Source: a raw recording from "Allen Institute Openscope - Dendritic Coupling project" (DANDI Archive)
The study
The project asks whether coupling between distal apical dendrites and cell bodies of visual cortical pyramidal neurons depends on how well visual input matches predictions. Mice were habituated to Gabor-patch sequences and natural movies, whose patterns were later violated.

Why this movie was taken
It is one excerpt of many recordings, not chosen for its content. An awake, head-fixed female mouse (647715, Rbp4-Cre;Camk2a-tTA;Ai93, 155 days), free to run on a wheel, expresses GCaMP6f in layer 5 pyramidal neurons (brighter when calcium rises). Two planes of the anteromedial visual area are imaged together by two-photon mesoscope: left, nominal depth 8 µm, aimed at apical dendrites; right, 342 µm, aimed at cell bodies. Bright cells can ghost at the same spot in the other panel. Gabor sequences ('rotate' block) run throughout: four 0.3 s images, then 0.3 s blank, every 1.5 s. Surprise sequences: 7.9-10.6, 22.9-25.6 and 48.4-50.1 s. Recorded running speed is 24-28 cm/s throughout. Acquired at 9.5 Hz, motion-corrected and denoised by the authors; three raw frames are averaged per frame (about 0.32 s), so single images are barely resolved. 160 frames, 0-50.12 s. Contrast is fixed but separate for each panel; scale not recorded; orientation may be rotated or mirrored.

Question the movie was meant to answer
How does calcium activity in each plane behave during regular and pattern-violating sequences, and are the two planes related?

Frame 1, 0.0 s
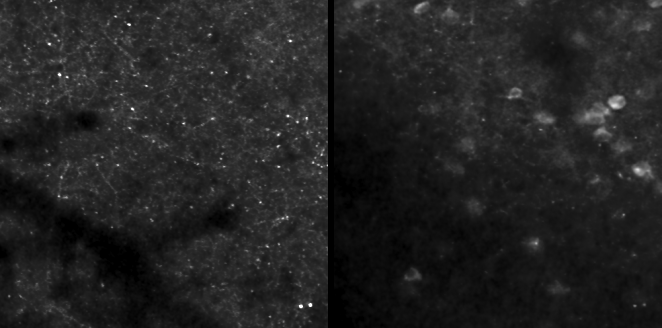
Layer 5 pyramidal neurons in the anteromedial visual area span both planes: their cell bodies lie deep, and each sends an apical dendrite up to a tuft just under the pia. Known work gives the two ends different inputs, with feedforward and local drive arriving mostly on basal and perisomatic dendrites and feedback from higher areas mostly on the tuft. Backpropagating spikes and dendritic calcium spikes can couple them. The experiment asks whether that coupling changes when a learned Gabor sequence is violated. GCaMP6f reports calcium entry during spikes, rising fast but decaying over hundreds of milliseconds.

The mouse is running, a state that often raises visual cortical gain, and the sequences are still regular. In the superficial plane, thin neurites and many bright puncta, probably dendrites cut in cross-section and perhaps some axonal boutons, surround branching dark gaps where blood vessels run. In the deep plane, a few somata show cytoplasmic rings around dim nuclei, with one brighter, compact cell beside a cluster, while others stay faint. A single frame cannot separate activity from indicator level or focus, so this is only a baseline. No dendrite can be traced to its soma, and the paired dots repeated in both panels are probably ghosts.

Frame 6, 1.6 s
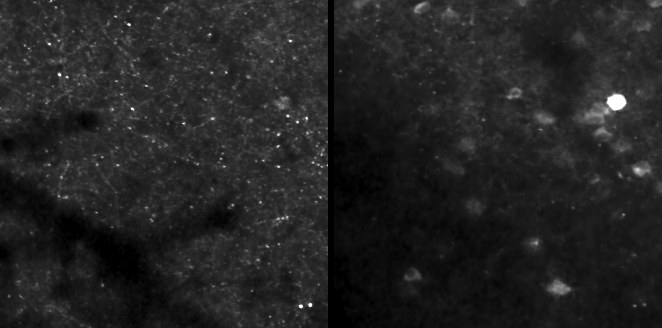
A layer 5 neuron has probably just fired a burst of action potentials. Its soma, the compact bright cell beside the cluster, holds steady through 1.3 s and then jumps to saturation within one averaged frame, as expected when spikes open voltage-gated calcium channels and GCaMP6f binds the calcium rushing in. Saturation hides the peak and so any spike count. A second, distant soma brightens more modestly in the same frame, while the cells touching the first barely change, so activity is sparse rather than a shared wave. Earlier, a faint soma near the top brightened at 0.3 s and faded over the next several hundred milliseconds, consistent with a smaller transient.

The new soma-shaped patch in the superficial plane sits exactly opposite the saturated cell, so it is almost certainly its ghost, not tuft calcium. One bright superficial punctum also rises in this frame, in step with the second soma. It lies opposite neither active cell, so it is not their ghost and could be a tuft branch in cross-section or a bouton, but one coincidence cannot link them. With regular sequences still running, these events cannot separate a visual response from spontaneous or running-related firing.

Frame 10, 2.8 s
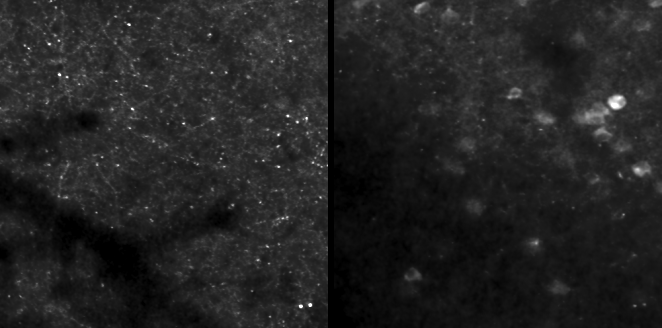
The two active neurons are now clearing calcium, probably because their bursts have ended and pumps and exchangers are extruding or sequestering the ion while GCaMP6f unbinds it. The compact soma stays saturated through 1.9 s, so clipping hides whether it fired again. By 2.2 s internal structure reappears, and it then dims more slowly toward its earlier brightness. The distant soma declines on a similar schedule and is faint by 2.8 s, so these cells were at least loosely co-active. That could reflect shared input or coincidence.

Another faint soma, well away from both, brightens modestly at 2.2 s and fades over the next frames, probably a small transient from a few spikes. The clustered neighbours still hold nearly steady.

The soma-shaped patch in the superficial plane fades as its deep counterpart leaves saturation, strengthening the ghost reading. The superficial punctum that rose with the distant soma peaks with it at 1.9 s and is back near its resting level by 2.2 s, a frame before the soma. A thin process clears calcium faster than a cell body, so the shared time course fits one neuron, though a single event does not establish it.

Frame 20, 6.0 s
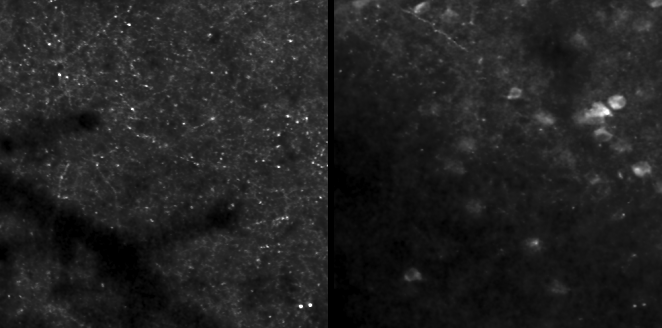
Neighbouring layer 5 neurons are firing in turn rather than together, so each probably reaches threshold on its own mix of inputs. At 3.2 s a soma at the far end of the cluster brightens abruptly, and it is still bright at 3.5 s before fading by 3.8-4.1 s, a brief transient. As it fades, the compact soma climbs again from 3.5 s and partly saturates at 3.8 s, probably from another burst, and has already dimmed by 4.4 s. After a quiet second, a different cluster cell, the one beside the compact soma, brightens sharply at 6.0 s while that soma stays dim, which argues against spillover of its light.

The compact soma's two bursts are about 2 s apart, not the 1.5 s sequence period, so it is not responding once per sequence.

Also at 6.0 s, a thin beaded neurite lights up in the deep plane, well away from these somata. It could be a dendrite or an axon collateral, and its parent cell is unknown. A faint superficial punctum rises briefly with the far-end cell at 3.2 s, far from the point opposite it, but other puncta flicker too, so coupling is unresolved.

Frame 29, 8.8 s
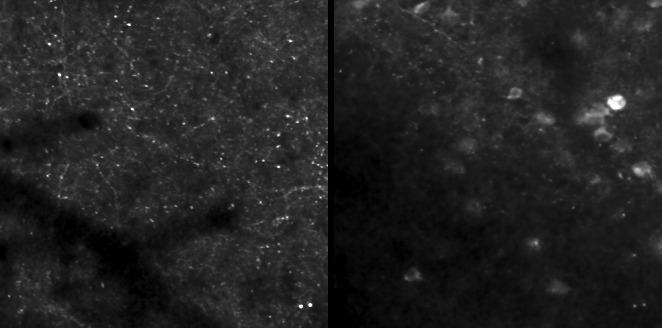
A deep neurite and a neighbouring neuron have been active together, which suggests a parent cell for the process that lit up at 6.0 s. At 6.3 s the neurite brightens strongly, along with a compact spot in line with it and a faint soma just beyond. All three are nearly back to baseline by 6.9 s. One neuron's spikes invading its dendrite would explain this, but the link is not visible. The cluster cell that fired at 6.0 s also decays by 6.9 s.

The deep somata then stay mostly quiet, including at 7.9 and 8.2 s as the surprise sequences begin. The compact soma brightens from 8.5 s and partly saturates at 8.8 s, probably another burst. It also burst during regular sequences, so this need not be a surprise response.

At 8.5 s a thin branching neurite in the superficial plane, near its edge, lights up along its visible length. A blurred soma cut by the edge of the deep plane brightens in the same frame, and both are still bright at 8.8 s. They do not lie opposite each other, so neither is a ghost. Somatic spikes invading that cell's tuft, or a tuft spike driving its soma, would explain the match, but one joint event without a traced connection does not establish coupling. Both begin before the fourth image, near 8.8 s, which is the one replaced in related work (PMC10860604).

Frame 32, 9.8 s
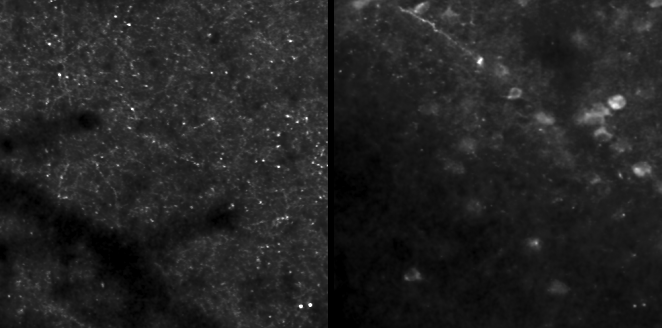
The neurite, the compact spot in line with it and the faint soma just beyond have lit up together again at 9.8 s. A second joint event makes chance overlap less likely and strengthens the idea that all three belong to one neuron, with spikes in the soma invading its process. The spot outshines the soma, perhaps because the soma lies partly out of focus. The first event came during regular sequences, so this cell is not responding only to the surprise.

Elsewhere, two other somata, one far below the cluster and one at the upper edge near the neurite, brighten at 9.1 s and then fade, probably after brief spiking. The compact soma is clearing calcium from its burst, and its neighbours stay nearly steady.

The superficial branch is near its resting level by 9.1 s, and the blurred soma at the deep plane's edge dims sharply in the same frame. Their shared decay fits one neuron, with the thin branch clearing first. At 9.1 s the superficial punctum that rose with the far-below soma at 1.6 s rises slightly with it again, close to the noise. No superficial process clearly accompanies the 9.8 s event.

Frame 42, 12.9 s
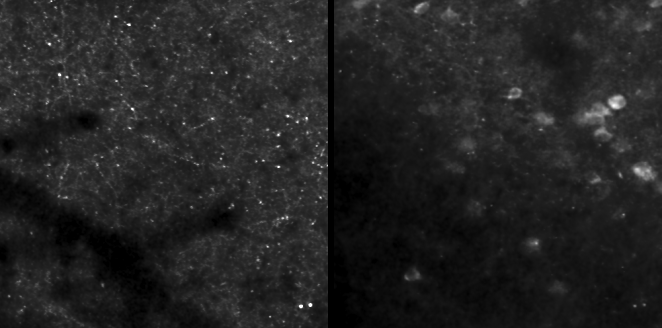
The imaged layer 5 neurons have mostly fallen quiet, probably because few reach spike threshold as the surprise sequences end and regular ones resume. The neurite, its in-line compact spot and the faint soma beyond are all back near baseline by 10.4 s. Their shared rise and fast decline again fit brief spiking in one cell, though the connection is still unseen. Most other somata hold steady through the 10.6 s switch, so this return to the learned pattern evokes no obvious population response. The compact soma brightens only modestly at 12.0-12.3 s, without saturating, probably from fewer spikes than in its earlier bursts.

About two seconds into the regular sequences, a soma at the field's edge below the cluster starts to brighten at 12.6 s and peaks at 12.9 s, probably from a few spikes. Its bright area also broadens toward the edge, so a touching cell may contribute. In the superficial plane, a small group of puncta lights up at 12.3 s, peaks at 12.6 s and is already fading at 12.9 s, one frame ahead of this soma and not opposite it. Calcium entry in a tuft branch that precedes its soma could look like this, but so could two unrelated events.

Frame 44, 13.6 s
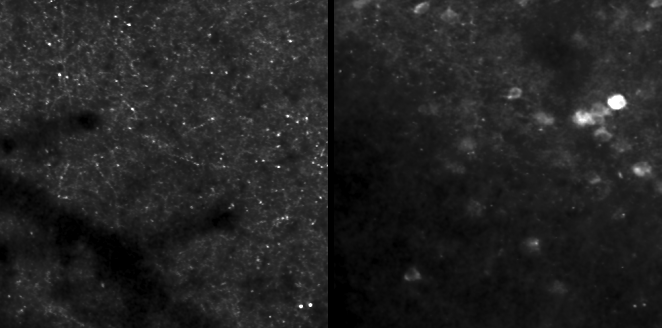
Two cells in the cluster region have fired in quick succession, probably each with a burst of spikes. The soma at the cluster's far end brightens sharply at 13.2 s and is brighter still at 13.6 s, when the compact soma jumps to saturation. They took the same order at 3.2 and 3.5-3.8 s, but then the far-end cell was fading as the compact one peaked, whereas now their bursts overlap more closely. The cells between them stay nearly steady, which argues against spreading excitation or spilled light. Shared input could set the order, but two pairings may be chance. Given the 1.5 s cycle, the pairs fall at different points in the sequence, so neither seems tied to one image, and both come during regular sequences.

The soma at the field's edge is clearing calcium. Its extension toward the edge dims too, fitting a touching cell or process with its own brief transient. A few faint superficial puncta rise slightly with the far-end cell, close to the noise, so they add little evidence about coupling.

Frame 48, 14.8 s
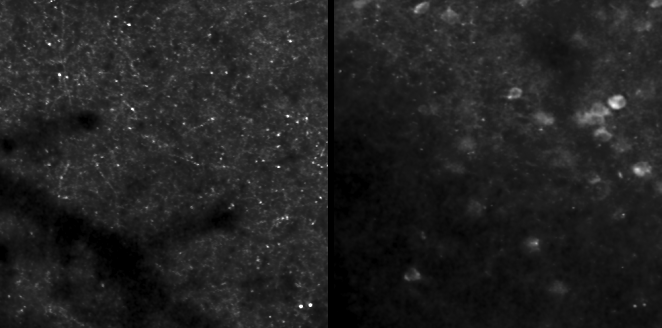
Both active cluster neurons are now recovering, probably because their bursts have ended and calcium is being pumped out or stored. The far-end soma has already dimmed by 13.9 s and is close to its neighbours' brightness by 14.2 s, so it clears quickly once firing stops. The compact soma leaves saturation more gradually: its darker interior, probably the nucleus, which GCaMP6f largely avoids, becomes distinct by 14.2 s, and its cytoplasm dims only slowly afterward. A larger calcium load or a higher resting indicator signal could explain the difference.

No other soma visibly starts a transient over these 1.2 s, most of one regular sequence. The learned images therefore do not drive these cells on every cycle, although single spikes could go undetected here. Superficial neurites also stay steady, so neither burst has a visible delayed tuft counterpart.

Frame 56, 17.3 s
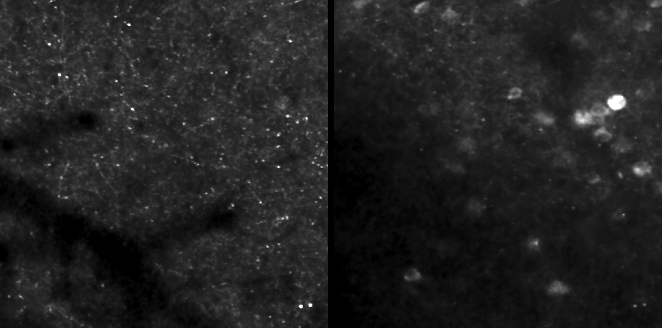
The far-end cluster neuron and the compact neuron have become active together again, first weakly and then strongly, probably because they share excitatory input. The compact soma brightens modestly by 15.8 s and the far-end soma by 16.1 s. Both have dimmed by 17.0 s, then jump at 17.3 s, when the compact one saturates, consistent with renewed bursts. A third strong pairing makes chance less likely. The far-end cell does not lead this time, so the fixed order suggested earlier does not hold, which weakens the idea that one drives the other. The cells between them stay nearly steady, so the input seems selective rather than general to the cluster.

A soma far below the cluster also brightens at 17.3 s, so the input may reach further, or it may be coincidence. All this occurs during regular sequences and does not recur every 1.5 s. The faint soma-shaped patch in the superficial plane lies opposite the compact soma and is probably its ghost; no tuft neurite clearly joins in.

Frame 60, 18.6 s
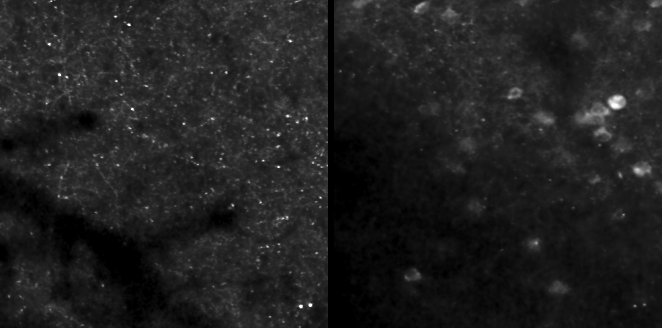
The compact neuron probably kept spiking after its cluster partner stopped, so their shared onset did not produce matched activity. The far-end soma is already dimming at 17.7 s and is near baseline by 18.0 s, while the compact soma becomes more completely saturated at 17.7 s and shows its internal structure again only by 18.6 s. If shared input started both, intrinsic excitability or additional private input could have prolonged the compact cell's burst, although a larger calcium load would also delay its recovery.

The compact soma's ghost in the superficial plane is strongest at 17.7 s and gone by about 18.3 s. Because the ghost is not clipped, it suggests that somatic calcium peaked near 17.7 s, then fell while the soma itself still looked saturated.

The soma far below the cluster also recovers by about 18.3 s. A faint soma above the cluster brightens modestly from 17.7 to 18.3 s, probably with a few spikes. Superficial neurites show no clear matching response.

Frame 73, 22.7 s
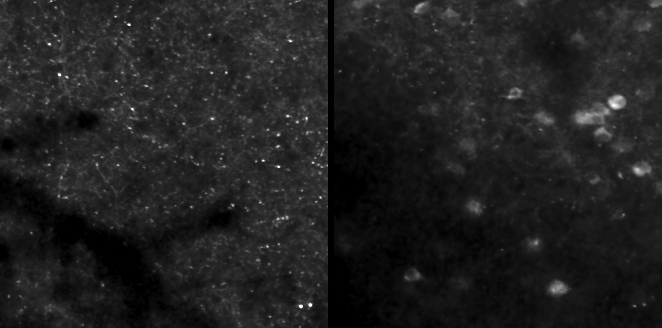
Layer 5 neurons keep firing one after another, probably as separate inputs bring different cells to threshold. The soma far below the cluster fires alone at 19.2-19.5 s, and the compact neuron brightens at 20.8-21.1 s, only partly saturating. The far-below soma then fires again at 22.1 s and is still bright at 22.7 s, by when the far-end cluster soma and a faint soma off to one side have also brightened. The staggered onsets suggest partly separate inputs.

The compact soma, recovering since 21.4 s, does not join these three, so its pairing with the far-end cell is not obligatory, which weakens the idea of a dedicated shared input.

The superficial punctum that rose with the far-below soma at 1.6 s jumps by almost a third in the same frame at 22.1 s and falls back sooner than the soma. This repeat strengthens the idea that it is a tuft branch, or an axonal bouton, of that neuron. It barely changes at 19.5 s. In V1, about 40% of layer 5 somatic events fade before reaching the tuft (PMC6974354), so a weak match does not rule out one cell.

The rises at 22.1 s clearly precede the surprise sequences at 22.9 s, so later activity must be judged against an already rising baseline.

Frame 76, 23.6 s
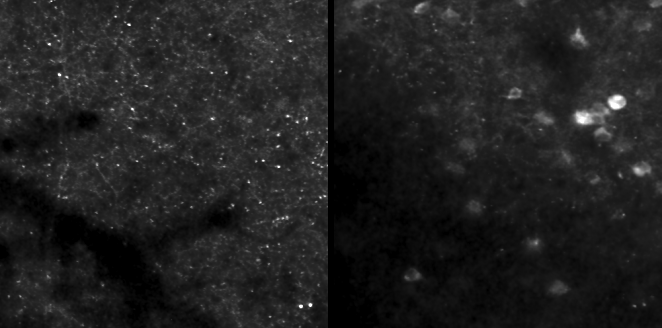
Activity in layer 5 has shifted between neurons as the surprise sequences begin. The soma far below the cluster is already dimming by 23.0 s, while the faint soma off to one side peaks at 23.0 s and is fading at 23.3 s, so their brief firing has probably ended. At 23.3 s the far-end cluster cell brightens further, along with the soma above the cluster. Both rise again by 23.6 s, consistent with continued spiking. A short tapering process on the upper soma also brightens, probably its proximal dendrite.

The compact soma follows at 23.6 s with a new burst. This renewed pairing again favours some shared input, even if not an obligatory one.

Several widely scattered superficial puncta begin to brighten together at 23.3 s and are stronger at 23.6 s. None lies opposite an active soma. They could be branches or boutons of one cell, or of several, and the upper and far-end somata are possible partners.

The rises follow the 22.9 s sequence onset, but they need not signal surprise. In related work with this task only the fourth image is replaced (PMC10860604), which here would be near 23.8 s, after these rises began.

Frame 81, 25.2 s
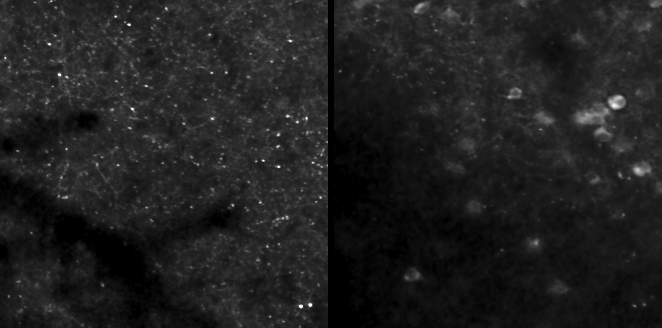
The neurons active at the start of the surprise sequences are now separating in time, which suggests that shared drive can start their activity but does not set its course. By 24.0 s the upper soma and its process have dimmed sharply, consistent with an abrupt end to firing. The far-end cluster cell is also fading, while the compact soma reaches saturation, probably through further spiking. It already shows internal structure again at 24.3 s, so it clips more briefly than in its burst near 17.7 s and probably took up less calcium.

At 24.3-24.6 s the far-end cell brightens again alone, then fades by 24.9 s, fitting a second brief burst on its own inputs.

The scattered superficial puncta are brightest at 23.6-24.0 s and mostly near rest by 24.6 s. They span the probable first replaced image, near 23.8 s, but their rise began before it, as did the compact cell's. The far-end cell's second rise starts about when the next sequence should begin, near 24.4 s, which leaves little time for a response to its first image. No comparable superficial group appears when the next replaced image should be due, near 25.3 s.

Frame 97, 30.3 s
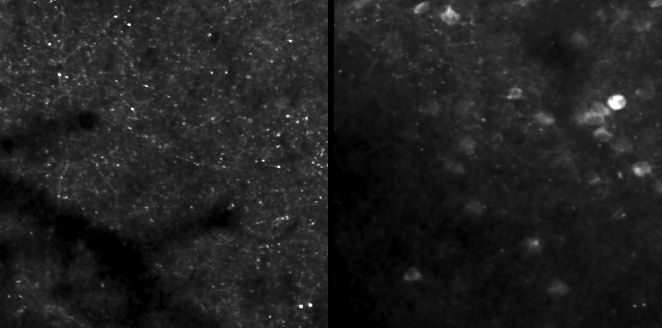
The compact neuron keeps cycling between bursts and recovery after the regular sequences resume at 25.6 s, so its strong firing clearly does not depend on the violation. Its soma saturates abruptly at 26.5 s, eases slightly and saturates again at 27.7 s, probably from repeated spiking. It shows internal structure by 28.4 s, dims through 29.3 s and partly saturates again at 29.9-30.3 s.

The far-end cluster cell joins only the first of these. It brightens at 26.8-27.1 s, just after the compact cell's onset, rises again more weakly at 28.7 s while that cell is recovering, and is dim at its next burst, so any shared input must be intermittent. The soma far below the cluster brightens at 28.4 s and fades by 29.0 s, and one at the upper edge brightens at 29.9-30.3 s, both probably from brief spiking.

The superficial punctum that has followed the far-below soma rises with it again at 28.4 s and is nearly back by 29.0 s. A recurring match at one spot, not opposite the soma, favours one neuron spanning both planes, although a bouton or a reliably co-active cell would look the same. No superficial process clearly tracks the compact cell's bursts.

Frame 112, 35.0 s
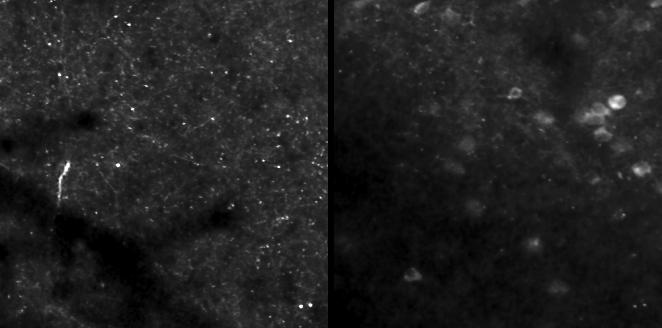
A superficial dendrite has probably just undergone a large, regenerative calcium event, the strongest tuft-plane signal so far. The branch beside the large vessel stays faint through 34.4 s, starts to brighten at 34.7 s and lights up along its visible length by 35.0 s. Calcium entry at one synapse would more likely stay confined, so a dendritic calcium spike, an NMDA spike or somatic spikes invading the branch are better explanations. A nearby punctum brightens too, perhaps another branch of the same tuft in cross-section. Earlier, a beaded process near the superficial plane's edge, with several nearby puncta, lit up at 31.2-31.5 s, a weaker event.

No sharply focused soma starts a strong transient with the branch, but a broad, blurred glow near the deep plane's edge rises faintly at 34.7-35.3 s, with a similar course and not opposite the branch. It could be an out-of-focus parent soma, though it also brightened near 22.7 s without the branch. The compact soma brightens repeatedly at 31.2, 33.1, 33.7 and 34.4 s but is already dimming as the branch rises. Another deep soma brightens at 31.8-32.2 s and fades well before it. Since regular sequences are running, a violation is not needed for this dendritic activity.

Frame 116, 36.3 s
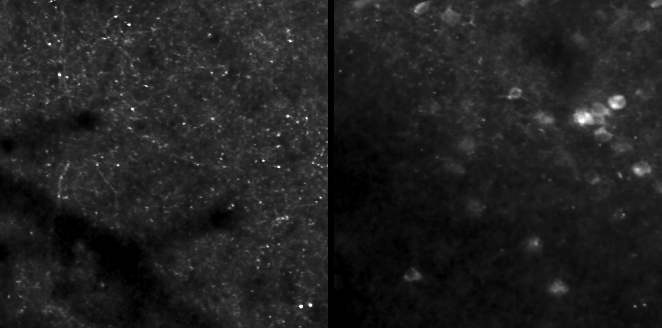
The superficial branch is rapidly clearing the calcium from its event. It dims sharply by 35.3 s and is near its faint resting level by 35.6 s, as does the nearby punctum. This matched rise and fall strengthens, without proving, the idea that they belong to the same tuft. Their speed suggests a brief influx rather than a sustained plateau, helped by a thin branch's high surface-to-volume ratio.

Two layer 5 somata then start firing. A soma far below the cluster brightens at 35.9 s and stays bright, while the far-end cluster cell rises at 35.9 s and more strongly by 36.3 s, probably with continued spiking. Somata in these two places were also active close together at 17.3, 22-23 and 28.4-28.7 s, so they may intermittently share input. The compact soma has not brightened by 36.3 s. In the superficial plane two separate puncta flare at 35.9 s, one nearly doubling, and fade at 36.3 s, and the punctum that has followed the far-below soma rises slightly. These could be tuft branches of either cell, but single coincidences do not show it.

Neither soma is likely to be the large branch's parent: coupled spikes would follow within milliseconds, not nearly a second. All this occurs during regular sequences.

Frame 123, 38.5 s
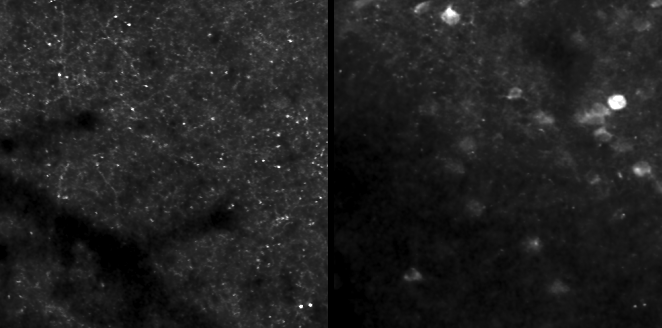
The compact neuron joins the far-end cluster cell after a delay, then bursts again with a different partner, probably because overlapping excitatory inputs recruit changing subsets of layer 5 cells. It partly saturates at 36.6-36.9 s, just as the far-end cell is dimming. The far-end cell is near baseline by 36.9 s, as is the soma far below the cluster, which suggests that both stopped firing early.

The compact soma dims gradually through 38.1 s, then saturates again at 38.5 s, consistent with a fresh burst. A soma near the upper edge brightens strongly in the same frame, including its short tapering process, as expected if spikes invade the proximal dendrite. The far-end cell stays dim, so it is not needed for the compact cell's burst.

The compact cell's two onsets are about 1.9 s apart during regular sequences, again not the 1.5 s cycle. The superficial branch stays near its resting level, with no clear tuft counterpart to either burst.

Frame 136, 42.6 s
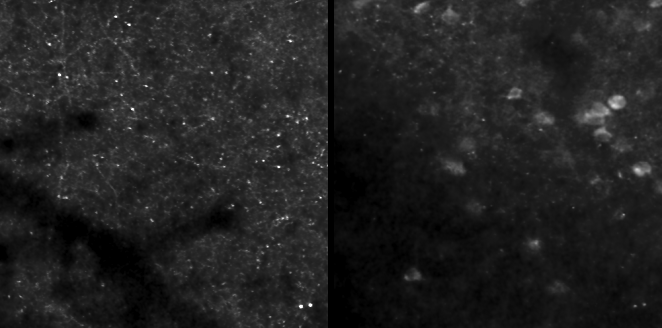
The active layer 5 neurons fire once more before a short lull, so their bursts did not end at 38.5 s. The upper-edge soma partly dims, brightens again at 39.4 s and then falls, consistent with a second burst. The compact neuron shows its interior again by 39.1 s and dims until 40.0 s, but climbs from 40.3 s and is largely saturated at 40.7 s, probably from another burst. The soma far below the cluster brightens briefly in that same frame. The upper-edge soma keeps fading meanwhile, so the compact cell's partners have changed again.

From about 41.3 to 42.3 s no imaged soma visibly starts a transient, probably because few receive enough excitation to burst, while the compact soma clears its calcium. The far-end cluster cell stays nearly steady throughout. At 42.6 s a faint soma well away from the cluster brightens alone, probably with a few spikes.

Nearly three regular sequences pass with only these separate events, so the learned images do not reliably drive the population here. Superficial neurites stay nearly steady, and the punctum that has followed the far-below soma does not rise at 40.7 s, so if the two belong to one neuron, not every somatic event reaches it.

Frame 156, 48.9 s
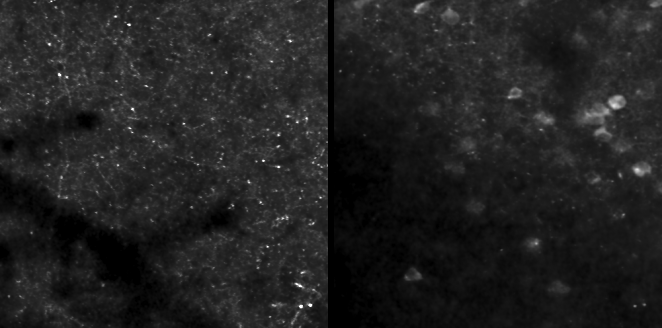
Superficial dendrites now carry striking activity, with three separate small groups of processes lighting up in turn, probably through regenerative calcium entry or invading somatic spikes. A patch of puncta brightens from 45.4 s, peaks at 45.7 s and is gone by 46.7 s; an elongated, beaded branch follows at 47.6-48.2 s; and at 48.5 s, once that branch has faded, several short branches flare together near a corner of the tuft plane, still bright at 48.9 s. Different places and times suggest different tufts or local domains rather than one shared wave.

In layer 5, the cluster cell beside the compact soma fires at 43.5-43.8 s and the far-end cell at 44.4 s. The compact cell starts to brighten by 45.7 s, partly saturates at 46.3 s and recovers by 47.0 s, when the far-end cell fires again. Its first weak rise overlaps the puncta, but they are fading as it peaks, and no soma clearly accompanies the later two events, so no partner is visible for these three groups.

The first two events occur during regular sequences. The third is already near its peak in the first frame after the 48.4 s onset, which leaves little time for a visual response and precedes the probable replaced image near 49.3 s, so it need not signal surprise.

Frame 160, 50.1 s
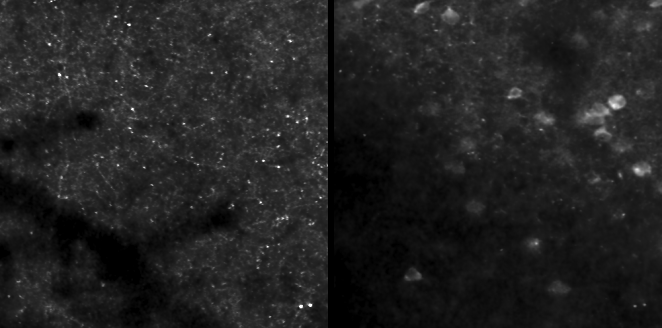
The tuft-plane processes that flared at 48.5-48.9 s are now clearing calcium together, probably because one brief regenerative event has ended in branches of the same tuft. They dim sharply by 49.2 s and are near baseline by 49.5 s, a brief influx like the branch event at 35.0 s. The paired bright dots nearby stay bright, so they are not part of the event.

At 49.5 s the outer end of the superficial branch that lit up at 8.5 s brightens again with a punctum beside it, peaking at 49.8 s. The blurred soma at the deep plane's edge rises and falls with it, at the same place as before. This second joint event, not opposite in the two planes, makes them the clearest candidate for one neuron's tuft and soma, though no dendrite connects them visibly. It follows the probable replaced image, near 49.3 s, but the 8.5 s event preceded its own, so surprise need not be the cause.

The upper-edge soma also brightens at 49.8 s, while the compact neuron stays below saturation, so there is no obvious population response. Across the movie, both planes show sparse, mostly asynchronous events during regular and surprise sequences alike. Two recurring cross-plane pairings suggest coupling in single cells, but this excerpt cannot show whether prediction changes it.

